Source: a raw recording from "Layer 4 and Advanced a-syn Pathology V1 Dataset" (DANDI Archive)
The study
Mice received alpha-synuclein preformed fibrils in primary visual cortex (V1) to seed Lewy-like aggregates, as found in Parkinson's disease and Lewy body dementia. Neuronal calcium was then imaged in vivo, in layer 4 (other mice, GCaMP8s, 3-6 months) and at an advanced stage (Thy1-jRGECO1a mice, 11-13 months).

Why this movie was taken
It is one of many runs, not chosen for what it shows, and may be uneventful. It is a spontaneous activity run in a live Thy1-jRGECO1a mouse, 11 months after injection; the file does not say whether fibrils or control. Two-photon imaging of V1; jRGECO1a, a red calcium indicator in excitatory neurons, brightens when they fire and does not label aggregates. Left: fluorescence, fixed contrast. Right: same field, dF/F above each pixel's 30th percentile, 0% (black) to +48% (white); fine speckle is noise, embossed edges are tissue motion. 150 frames, 0-59.6 s, about 0.4 s apart, each averaging 4 raw frames (10 Hz; raw frames 4-603 of 3000), so fast events are blurred. Rigidly aligned and smoothed; bleaching not corrected. Scale not recorded; view may be rotated or mirrored.

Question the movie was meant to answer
Is there spontaneous calcium activity in this field during the minute, and if so where, when and how synchronous is it?

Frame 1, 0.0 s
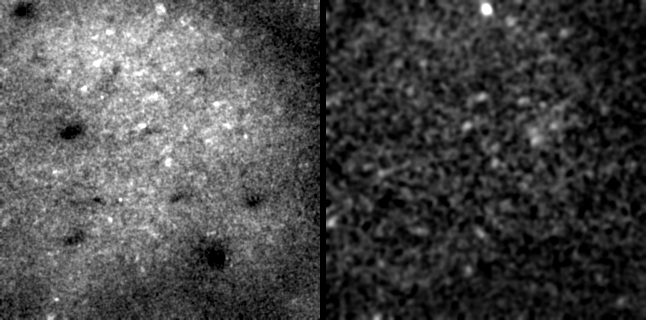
This is visual cortex of an aged, awake or lightly behaving mouse (the file does not give its state), where excitatory neurons carry jRGECO1a. Each spike opens voltage-gated calcium channels, calcium binds the indicator, and fluorescence jumps, then decays as pumps and buffers clear it; the half-decay is only about 0.11-0.18 s in other Thy1-jRGECO1a mice (PMC6181368). Without a stimulus, such firing comes from recurrent cortical circuits, thalamic input and arousal. The run asks how much of it occurs and how synchronously; in other work, synuclein aggregates alter excitability and synapses, but this animal's treatment is unknown.

Resting fluorescence is mostly a haze of neuropil, the fine dendrites and axons, rather than clear rings of cell bodies. The dark round gaps are probably blood vessels, which lack indicator. The small bright points may be dendrites or boutons cut in cross-section, jRGECO1a stored in lysosomes, as known in these lines (PMC6181368), or lipofuscin.

Neuropil is raised over most of the field, by about 7% on average, so the network may be in a broad, weak co-activation; settling near the start of the run could also do this. One compact structure at the field's edge is strongly elevated, a few spots weakly, and a faint thin streak may be a dendrite or axon. Whether these signals are transients needs later frames.

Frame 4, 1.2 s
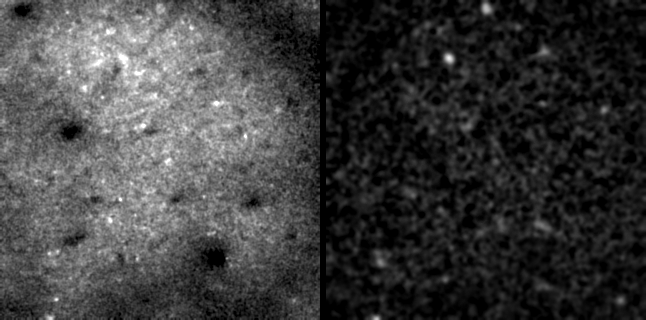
One small process or cell fragment in the upper part of the field undergoes a calcium rise. It is weakly raised at 0.4 s, strongly bright by 0.8 s and only slightly dimmer at 1.2 s. A fast rise and slower fall would fit a short burst of spikes loading jRGECO1a faster than calcium is cleared, probably in a dendrite cut in cross-section or a small part of a soma.

The compact structure at the field's edge stays high until 0.8 s and then falls by half, so its signal does change over time. It declines as the other is still high, giving no sign of shared drive. The thin streak also fades, and a faint new spot appears elsewhere.

Neuropil over the whole field is losing signal, from about 7% to 3% above its resting level in 1.2 s. A subsiding spell of shared input would fit, though settling of the indicator or illumination near the start of the run cannot be excluded. The fine texture of inactive tissue stays the same, so the dimming of resting points is probably part of this general fall and not a change of depth.

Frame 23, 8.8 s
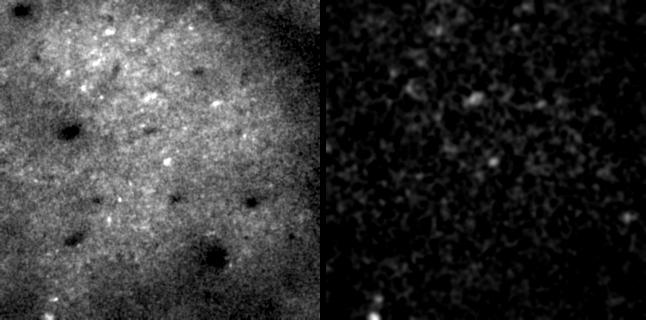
The excitatory network keeps firing sparsely, with two brief moments of weak, broader co-activation. The small process that brightened at 0.8-1.2 s is back near baseline by 2.4 s, which fits a calcium transient being cleared. Neuropil, too, is back at rest by 2.8 s. At 4.4-4.8 s it rises by 2-3% across the field, and by 5.2 s a cluster of neighbouring processes on one side is strongly bright while the opposite side falls to baseline, so this excitation is partly local. Neuropil rises by a similar amount at 8.0-8.4 s, mostly in the upper half. A shared volley of synaptic input or an arousal fluctuation could do this; the fine texture changes little, so depth can explain only a small part.

Between and after these moments different small structures take turns. A process below the field's centre is weakly raised at 4.4 s and strong at 5.6-6.4 s, an elongated one is up at 7.6 s, and another elongated one plus the process at the centre at 8.8 s, as a bright structure at the field's edge rises again. This changing membership suggests mostly independent firing in separate, probably dendritic, processes, rather than one repeating ensemble.

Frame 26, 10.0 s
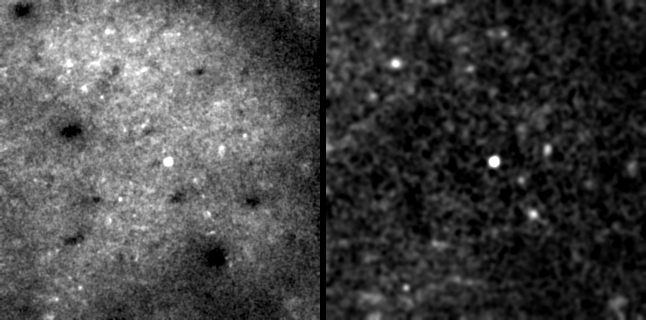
One small process near the middle of the field brightens over about two seconds, but the plane being imaged starts to change with it. The signal is weak at 8.0-8.4 s, higher at 8.8 s, near the top of the display range at 9.2 s and at it from 9.6 to 10.0 s. Repeated spikes adding calcium faster than it is cleared could do this, probably in an apical dendrite cut in cross-section. However, the fine texture of inactive tissue begins to depart from its earlier pattern over the same steps, and a structure slightly above or below would also brighten in place as it came into focus. Its fixed position at an already visible point does not decide between these.

Other spots join at 9.6 s and some strengthen by 10.0 s, while the earlier elongated structure and the edge structure fade. Neuropil rises too, from about baseline at 9.2 s to about 5% above it at 10.0 s, mostly on the upper side and toward the opposite margin. This may be real shared input, perhaps with arousal or a movement that also displaces the brain; in other mice, locomotion shifts visual cortex axially by several microns (PMC7318612).

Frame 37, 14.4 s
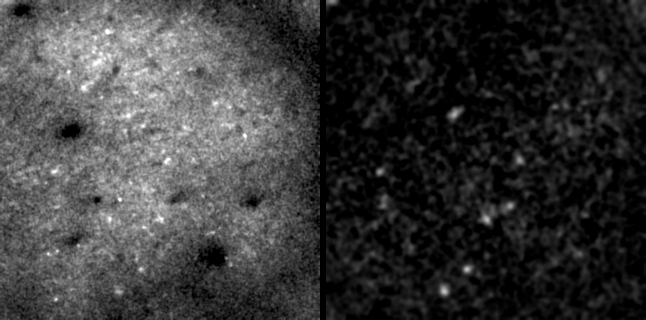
The neuropil has its broadest rise since the start of the run, then subsides while the compact signals stay. At 10.8 s neuropil stands about 7% above rest, most in the upper field, and it is down to about 2% by 11.6 s. A brief shared volley or arousal change, cleared within a second, would fit.

The central process outlasts it, staying at the top of the display range through 13.2 s; it is still strong at 13.6 s and fades by 14.4 s. Neighbouring spots rise at different times, and another process builds from 11.6 s to a peak near 12.4-12.8 s. About twenty sites are clearly bright in this period, and nearly all fade together by 14.4 s, when a different, weaker set appears.

The inactive tissue follows the same course: its fine texture departs most at 12.4-12.8 s, a vessel lying in the plane sharpens, and the old pattern returns by 14.4 s. The tissue has therefore moved to another depth and back. Most of these compact signals are probably structures of that depth passing through focus, and the apparent four-second plateau of the central process is not evidence of sustained calcium; firing within it remains possible, but the display limit hides it.

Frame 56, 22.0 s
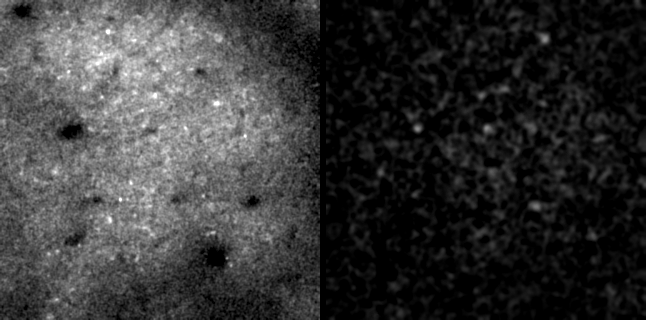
The excitatory network becomes quieter, and a process below the field's centre gives a clear transient in stable tissue. It is raised at 14.0-14.4 s, at baseline by 15.2 s, near its peak from 16.4 to 18.0 s and largely down by 18.8 s. It is the site that was strong at 6.0-6.4 s. Since the resting texture has its usual pattern from about 16 s, repeated bursts of one neuron are the likely cause. With the fast decay of jRGECO1a, a rise of nearly two seconds needs continued spiking.

Near one margin, a structure strong at 15.6-16.0 s fades as a second one close beside it peaks at 16.8 s. The aligned tissue does not move by that distance, so these are probably two neighbouring processes, or two parts of one, active in turn. An elongated process in the upper half, bright at 14.4-15.6 s, reappears weakly at 20.4-20.8 s.

Nearly all is quiet at 19.6 s. At 20.0-20.4 s neuropil on the lateral side rises together with a cluster of compact sites there, while the opposite upper region sinks to baseline; by 20.8 s this has mostly gone. Local input would fit. Only scattered weak spots remain at 22.0 s, without field-wide synchrony.

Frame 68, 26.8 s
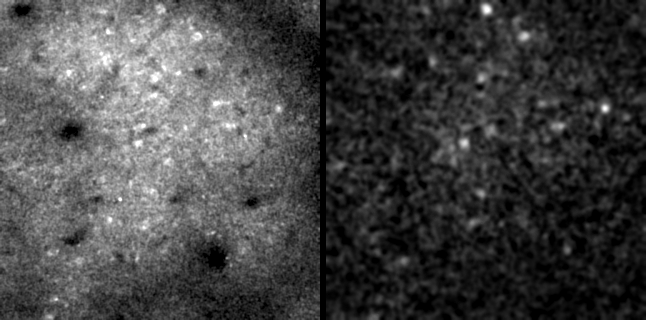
The excitatory network stays mostly quiet until 26.0 s, then enters its largest neuropil rise since 10.8 s. Up to then, small processes change singly: one below centre strengthens at 22.8 s and fades by 23.6 s, and another beside a vessel is weakly raised at 25.2-26.0 s. Faint neuropil rises at 22.8 and 24.4 s do not last.

By 26.8 s, neuropil is raised by about 5%, mainly in the upper and middle parts, and about ten compact structures are up together. One in the upper field was already bright at 26.0 s; most others appear within 0.8 s, including one just above and beside the central process, which itself stays low. A shared synaptic volley or an arousal change could recruit many dendrites this quickly.

Unlike at 10-13 s, the fine texture of inactive tissue keeps its usual pattern, so a comparable change of depth is absent and the rise is probably real neuropil activity. Most of the new bright profiles in the tissue are then the active structures themselves. Very small movements remain possible.

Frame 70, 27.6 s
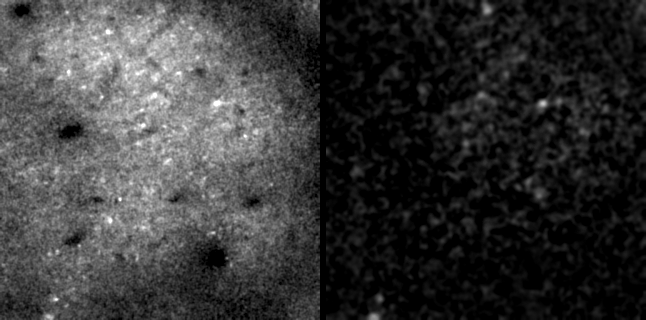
The broad co-activation ends within about 0.8 s. Neuropil across the upper and middle field is still about 4-5% up at 27.2 s, but by 27.6 s only a faint patch above centre remains. Most compact structures fade with it: the one just above and beside the central process is still strong at 27.2 s and weak by 27.6 s, while the one toward the lateral margin dims and then disappears. The central process itself is hardly raised. This speed fits calcium being cleared after a brief shared volley.

The inactive tissue keeps the same fine texture before, during and after the event. Signals that fade in place while the texture stays put meet the test I set at 26.8 s, which favours real activity over a change of depth.

The members do not share one time course. An elongated process in the upper half, weak at 26.8 s, is strong from 27.2 to 27.6 s, and a structure at the field's upper edge, high at 26.8-27.2 s, fades more slowly than the rest. Shared excitation with different bursts in each process would fit, so the co-activation is partial rather than locked.

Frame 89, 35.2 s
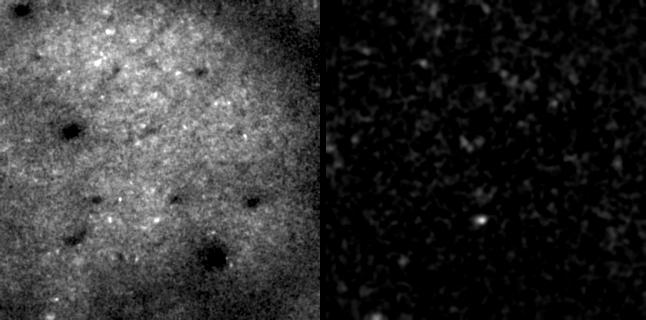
The excitatory network returns to sparse, alternating activity, and one process below the field's centre gives the clearest repeated signal. It reaches the top of the display range at 30.0 s, is weaker at 31.2 s and near baseline at 32.8 s, then is weakly raised at 34.0 s and strong again at 35.2 s. It is the same site that was strong at 6.0-6.4 s and at 16.4-18.0 s, so it has now risen four times. The inactive tissue around it keeps its fine texture through both of the latest rises, so repeated bursts in one neuron, probably seen in a dendrite, are the best explanation.

Other structures act separately: one in the upper field is up at 28.4-28.8 s, the same process that was bright at 0.8-1.2 s, and one beside a small vessel only at 33.6-34.4 s.

Neuropil is weakly raised at 30.0-30.4 s and again, by almost 3%, at 34.0-34.4 s, with near silence at 32.8 s between. At 34.0-34.8 s several spots join, but most fade by 35.2 s as the process below centre strengthens. Brief shared input could explain this; sustained synchrony is not supported.

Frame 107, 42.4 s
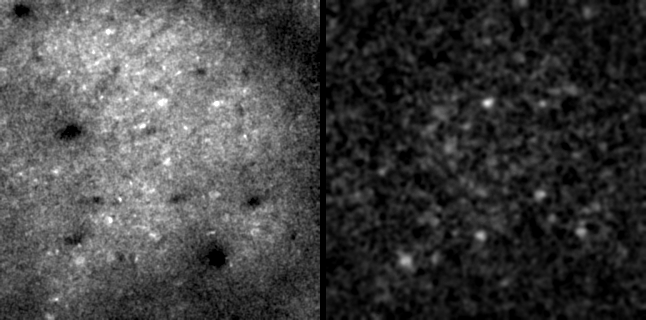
The excitatory network falls almost silent, then shows its most widespread rise since 26.8 s. The process below centre loses most of its signal by 36.4 s, as expected if pumps clear its calcium after a burst. Near silence at 38.8 and 41.2 s, when neuropil lies 3-5% under its usual level, brackets a small local event at 39.6-40.0 s, when two neighbouring patches above centre rise together, perhaps parts of one dendritic arbor. Two separate sites in the upper field are raised at 37.6 s, down at 38.8 s and raised again at 40.0 s, so they may share input.

By 42.4 s, neuropil is about 5% up nearly everywhere and several compact structures are up. The rise climbs evenly from 41.6 s in every part of the field. The process below centre joins at its start, weakly, at 42.0 s; the structure near it at 42.4 s is a separate neighbour. A shared volley or arousal could recruit them.

The fine texture of inactive tissue does not change with this rise, so a depth shift like that at 10-14 s is absent. The edge structure does disappear at both 37.6 and 42.4 s, so slight movement may accompany it.

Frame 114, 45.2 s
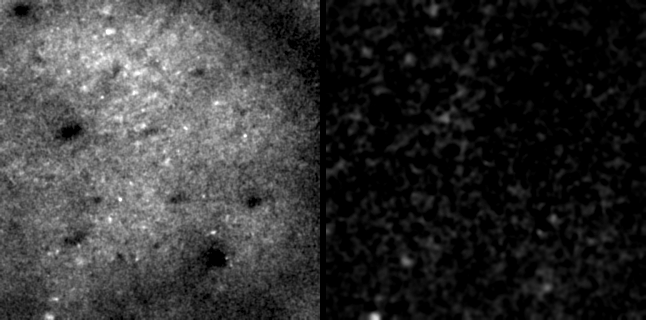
The co-activation in the excitatory network peaks at 42.8 s, then gives way to near silence. Neuropil is then about 6% above rest, almost equally in all parts of the field, and about twenty compact sites are up at once, more than their separate timings would produce by chance. They do not peak together: a process in the upper field and one toward the lower margin are strongest at 42.8 s, while two other upper processes, weak then, reach the top of the display range at 43.2 s as the first fades. Nearly all are weak or gone by 44.0 s. Staggered bursts during shared excitation, followed by calcium clearance, would fit.

Two neighbouring sites above centre then peak in turn, at 44.4 and 44.8 s, probably separate dendrites. The process toward the lower margin stays raised until 44.8 s, so the collapse is not uniform.

By 45.2 s one side is at or below baseline while the upper opposite side keeps faint signal, as if shared input had fallen. Inactive texture stays close to its usual pattern throughout, so this is the best candidate so far for genuine, partial synchrony. Slight movement, hinted at by the edge structure's return, and a common arousal signal remain possible.

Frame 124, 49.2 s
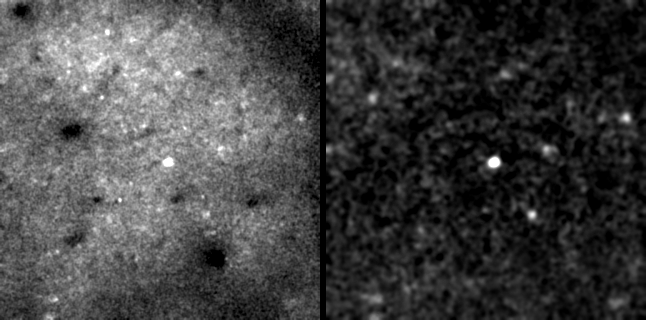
The excitatory network sinks to near silence, then one central process brightens as the tissue again begins to change depth. Before the lull, a process above centre and an elongated one beside a small vessel are weakly raised at 46.4 s, stronger at 47.2 s and gone by 48.0 s. Overlapping bursts would fit; the inactive texture is normal then.

At 48.0-48.4 s neuropil is almost entirely at baseline. The central process begins to rise at 48.4 s, is near the top of the display range at 48.8 s and holds there at 49.2 s. The fine texture of inactive tissue starts to drift at 48.0-48.4 s and moves further at each step, as it did when this process brightened at 9-10 s, and some of the same companions return by 49.2 s, including its lateral neighbour and one below and lateral to it. The repeat of the same set with the same change of texture suggests that structures of a nearby depth are coming into focus. A burst in the central process may add to its steep rise, but cannot be separated from this.

Neuropil climbs from about 4% below its usual level to 4% above it within 0.8 s, faster than the texture changes. Real shared input, perhaps with a movement or arousal, is likely to contribute.

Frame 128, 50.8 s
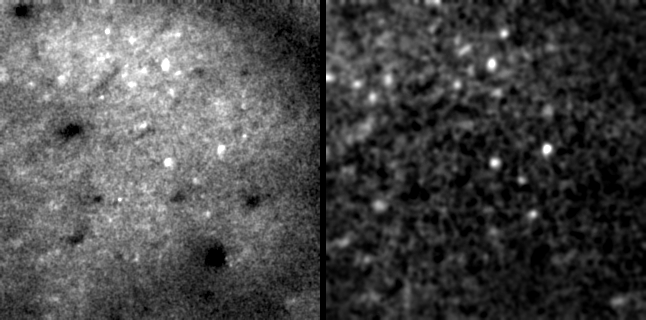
The imaged tissue moves steadily to a second depth, and a familiar set of compact structures comes up with it. The central process stays near the top of the display range until 50.4 s and dims slightly by 50.8 s. Its lateral neighbour, clear at 49.2 s, climbs to the top of the range by 50.4 s. Separate bursts could give these opposite courses, but the fine texture of inactive tissue is already far from its resting pattern at 50.0 s and changes most by 50.8 s. Two structures centred at slightly different depths would also brighten and dim in turn, so this is not good evidence for independent firing.

At 50.4 s several upper processes appear together and most strengthen by 50.8 s. Many of these sites, like the central process and its neighbour, were bright at 10-13 s and quiet in between, which points to a return to the same plane.

Neuropil rises at the same time, from about 2% above rest at 50.0 s to 6% at 50.8 s, most in the upper field. At 12.4 s, with a similar change of texture, it was only about 2% up, so depth alone probably does not explain this. Local shared input, perhaps with movement, may contribute.

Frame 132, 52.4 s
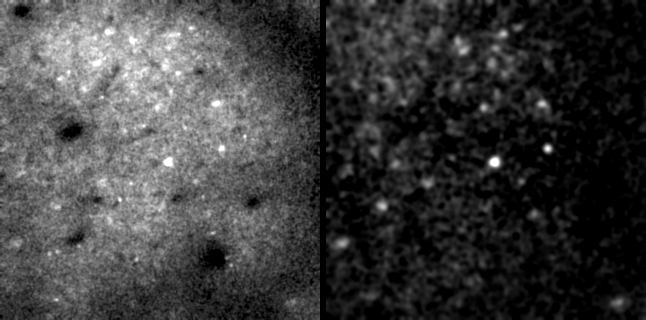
The upper-field signals wane as the tissue drifts partly back toward its usual depth. The strongest upper process is at the top of the display range at 50.8 s, a little weaker at 51.2 s and about half as bright from 51.6 s on. Its companions fade more gradually, and neuropil falls from about 6% to 2% above rest, reaching baseline on the lateral side by 52.0 s. Calcium clearance after a brief volley and the drifting plane probably both contribute, since the fine texture of inactive tissue moves back over the same steps.

The central process never returns to baseline: it dips to its lowest at 51.2 s, just after the texture was furthest from normal, then climbs to the top of the range by 52.4 s as the texture partly recovers. A second burst could do this, but so could a structure whose best focus lies between the two depths. Its lateral neighbour sags slightly at 52.0 s.

A process at the opposite margin peaks separately at 51.6-52.0 s, and a profile above the lateral neighbour appears at 51.6-52.0 s. The latter has also risen several times in stable tissue, for example at 20.4 and 27.2 s, so for it a real burst is likely.

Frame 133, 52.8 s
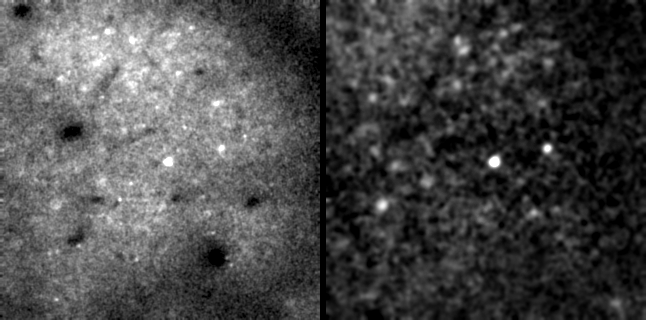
The network is starting a new broad rise, and the tissue is moving away from its usual depth again. Neuropil climbs within 0.4 s from about 2% to 6% above rest, in every part of the field, including the lateral side and the region below centre. Most compact structures gain signal too: the lateral neighbour brightens back to the top of the display range, the central process stays there with any further rise hidden, and many new spots appear. Shared synaptic input or an arousal change could act this quickly.

A few go the other way. The profile above the neighbour loses about a third of its signal, a few upper spots dim, and a process at the opposite margin weakens after its peak at 52.0 s. Calcium clearance after separate bursts would fit for these.

The fine texture of inactive tissue reverses its partial recovery, and thin dark vessel streaks become clearer. A change of depth therefore accounts for part of the compact gains, while the field-wide neuropil rise probably includes real activity.

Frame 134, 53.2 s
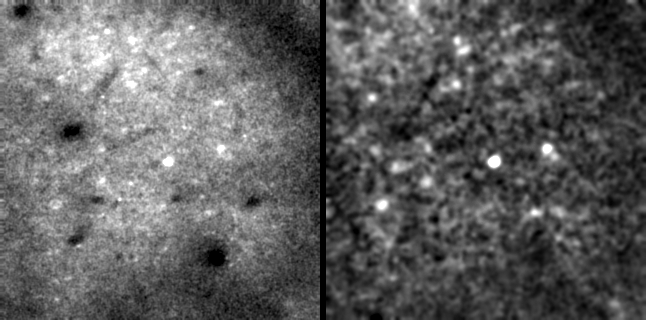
The excitatory network moves within 0.4 s into the largest co-activation of the recording so far. Neuropil jumps to about 13% above rest, twice its level at 10.8 s or 42.8 s, and every part of the field takes part, the upper part most. Compact structures above centre, on the side opposite the lateral neighbour and below it strengthen together. A shared synaptic volley or an arousal change could depolarise many dendrites this quickly.

The central process stays at the top of the display range, so its further course is hidden. Its lateral neighbour is at that level too and gains a smaller companion beside it, perhaps a branch or an adjacent dendrite. Both were already bright, so the broader event did not start them.

The fine texture of inactive tissue is now about as far from its resting pattern as at any time, so many of the compact gains, including perhaps the companion, are structures brought into focus. Depth is a weaker explanation for the neuropil: at 12.4 s a similar displacement left it only about 2% up. A movement or arousal that both excites the cortex and shifts the brain would account for the two together, but this is a guess.

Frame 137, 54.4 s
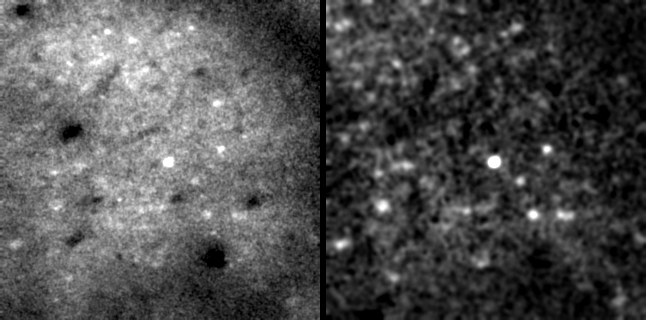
The broad co-activation peaks at 53.6 s and then subsides, while the displaced tissue stays where it is. Neuropil falls from about 13% to 8% above rest by 54.4 s, though the fine texture of inactive tissue has hardly begun to return. Since the plane is nearly constant, this decline is probably real: shared excitation ending and calcium being cleared.

The central process stays at the top of the display range throughout, since 52.4 s. This period of bright signal spans the same displaced plane as at 9.6-13.2 s, so it probably shows a structure brought into focus; whether it is also spiking cannot be told at the display limit. Its lateral neighbour loses its companion by 54.0-54.4 s.

Two processes below and lateral to them strengthen by 53.6 s; the one nearer the centre, already seen at the other depth at 10-13 s, stays at the top of the range, while the elongated one beside it has begun to fade by 54.4 s. A smaller one between them and the centre builds to 54.4 s. These differing courses in a nearly steady plane allow separate bursts on top of the change of depth.

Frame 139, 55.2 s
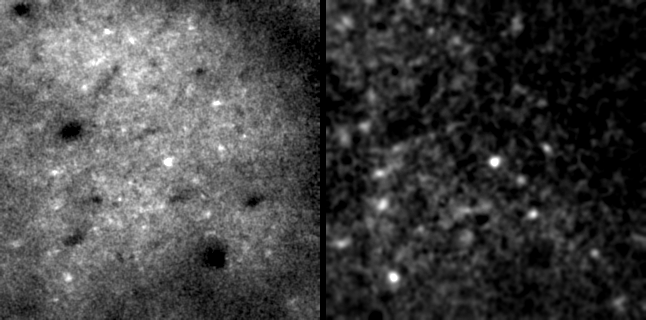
The compact structures around the centre dim together as the tissue begins to move back to its usual depth. The area of the central process at the top of the display range shrinks stepwise from 54.4 to 55.2 s, and its lateral neighbour, the small process between them and the compact one below dim gradually in place. The elongated one beside the latter, already fading, is low by 54.8-55.2 s. The fine texture of inactive tissue recovers over the same steps, so these structures are probably leaving focus, with calcium clearance possibly adding to it.

One process low in the field, toward the opposite margin, does the reverse: moderate at 54.4 s, it reaches the top of the range by 54.8 s and stays so. The same site also brightened at 16.4-18.4 s, when the tissue was steady, so a real burst is likely here, helped perhaps by focus.

Neuropil on the upper lateral side sinks to baseline while the opposite side keeps faint signal, with an average about 4% above rest. Waning shared input, perhaps with slight tilt, would fit. Activity is becoming sparse again.

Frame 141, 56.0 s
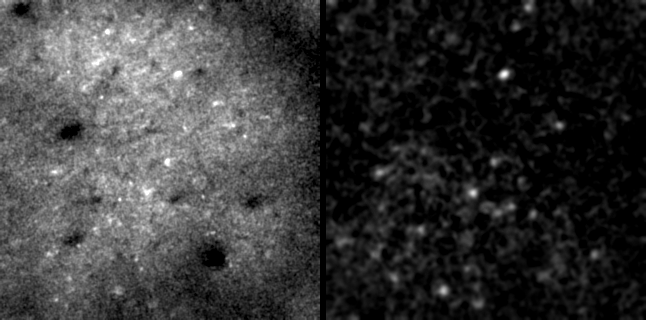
The tissue returns most of the way to its usual depth, and the central group of signals goes with it. The central process falls stepwise from strong at 55.2 s to weak by 56.0 s as the fine texture of inactive tissue recovers, just as at 13.6-14.4 s. The fall therefore mainly marks the end of the displaced period; calcium clearance may add to it. The lower process that peaked at 54.8 s, and several toward the opposite margin, also dim.

Others take over at different times. A process just below centre and another low in the field are raised by 55.6 s; the first strengthens slightly by 56.0 s. The low one was also up at 14.0 s, at the matching moment of the earlier return, so it may be passing through focus.

A process in the upper field, beside a small vessel, starts weakly at 55.6 s and is very bright by 56.0 s, while neuropil around it falls. This site also reached the top of the display range at 43.2 s and rose at 29.6 s, both in steady tissue, so a real burst without local shared input is the likeliest cause. The network shows turnover, not synchrony.

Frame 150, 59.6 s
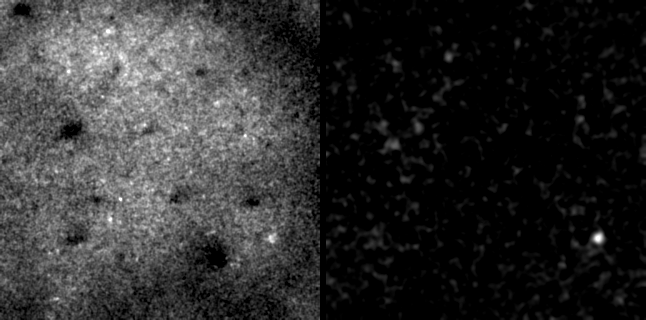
The excitatory network ends the minute nearly silent, with two processes active in turn. The upper process beside a small vessel reaches the top of the display range by 56.4-56.8 s, holds it through 57.6 s, is weaker at 58.4 s and gone by 59.2 s. Neuropil is then at its lowest of the whole minute, about 6% under its usual level, and the texture of inactive tissue is nearly constant while the signal falls from maximum to nothing. Real activity is therefore likely, shared input unnecessary. With a half-decay of 0.11-0.18 s in other Thy1-jRGECO1a mice (PMC6181368), a plateau of well over a second needs sustained spiking.

The other spots, including the central one, are mostly lost by 56.8 s as the displaced period ends. A process lateral to the largest vessel appears at 58.8 s, is strong by 59.2 s and persists at 59.6 s; a burst is likely.

Over the minute, spontaneous calcium activity is present, sparse and mostly asynchronous, with partial co-activation best supported at 42.8 s. The long central signals at 9-14 and 48-56 s mainly reflect a change of depth. Nothing here identifies a synuclein effect.

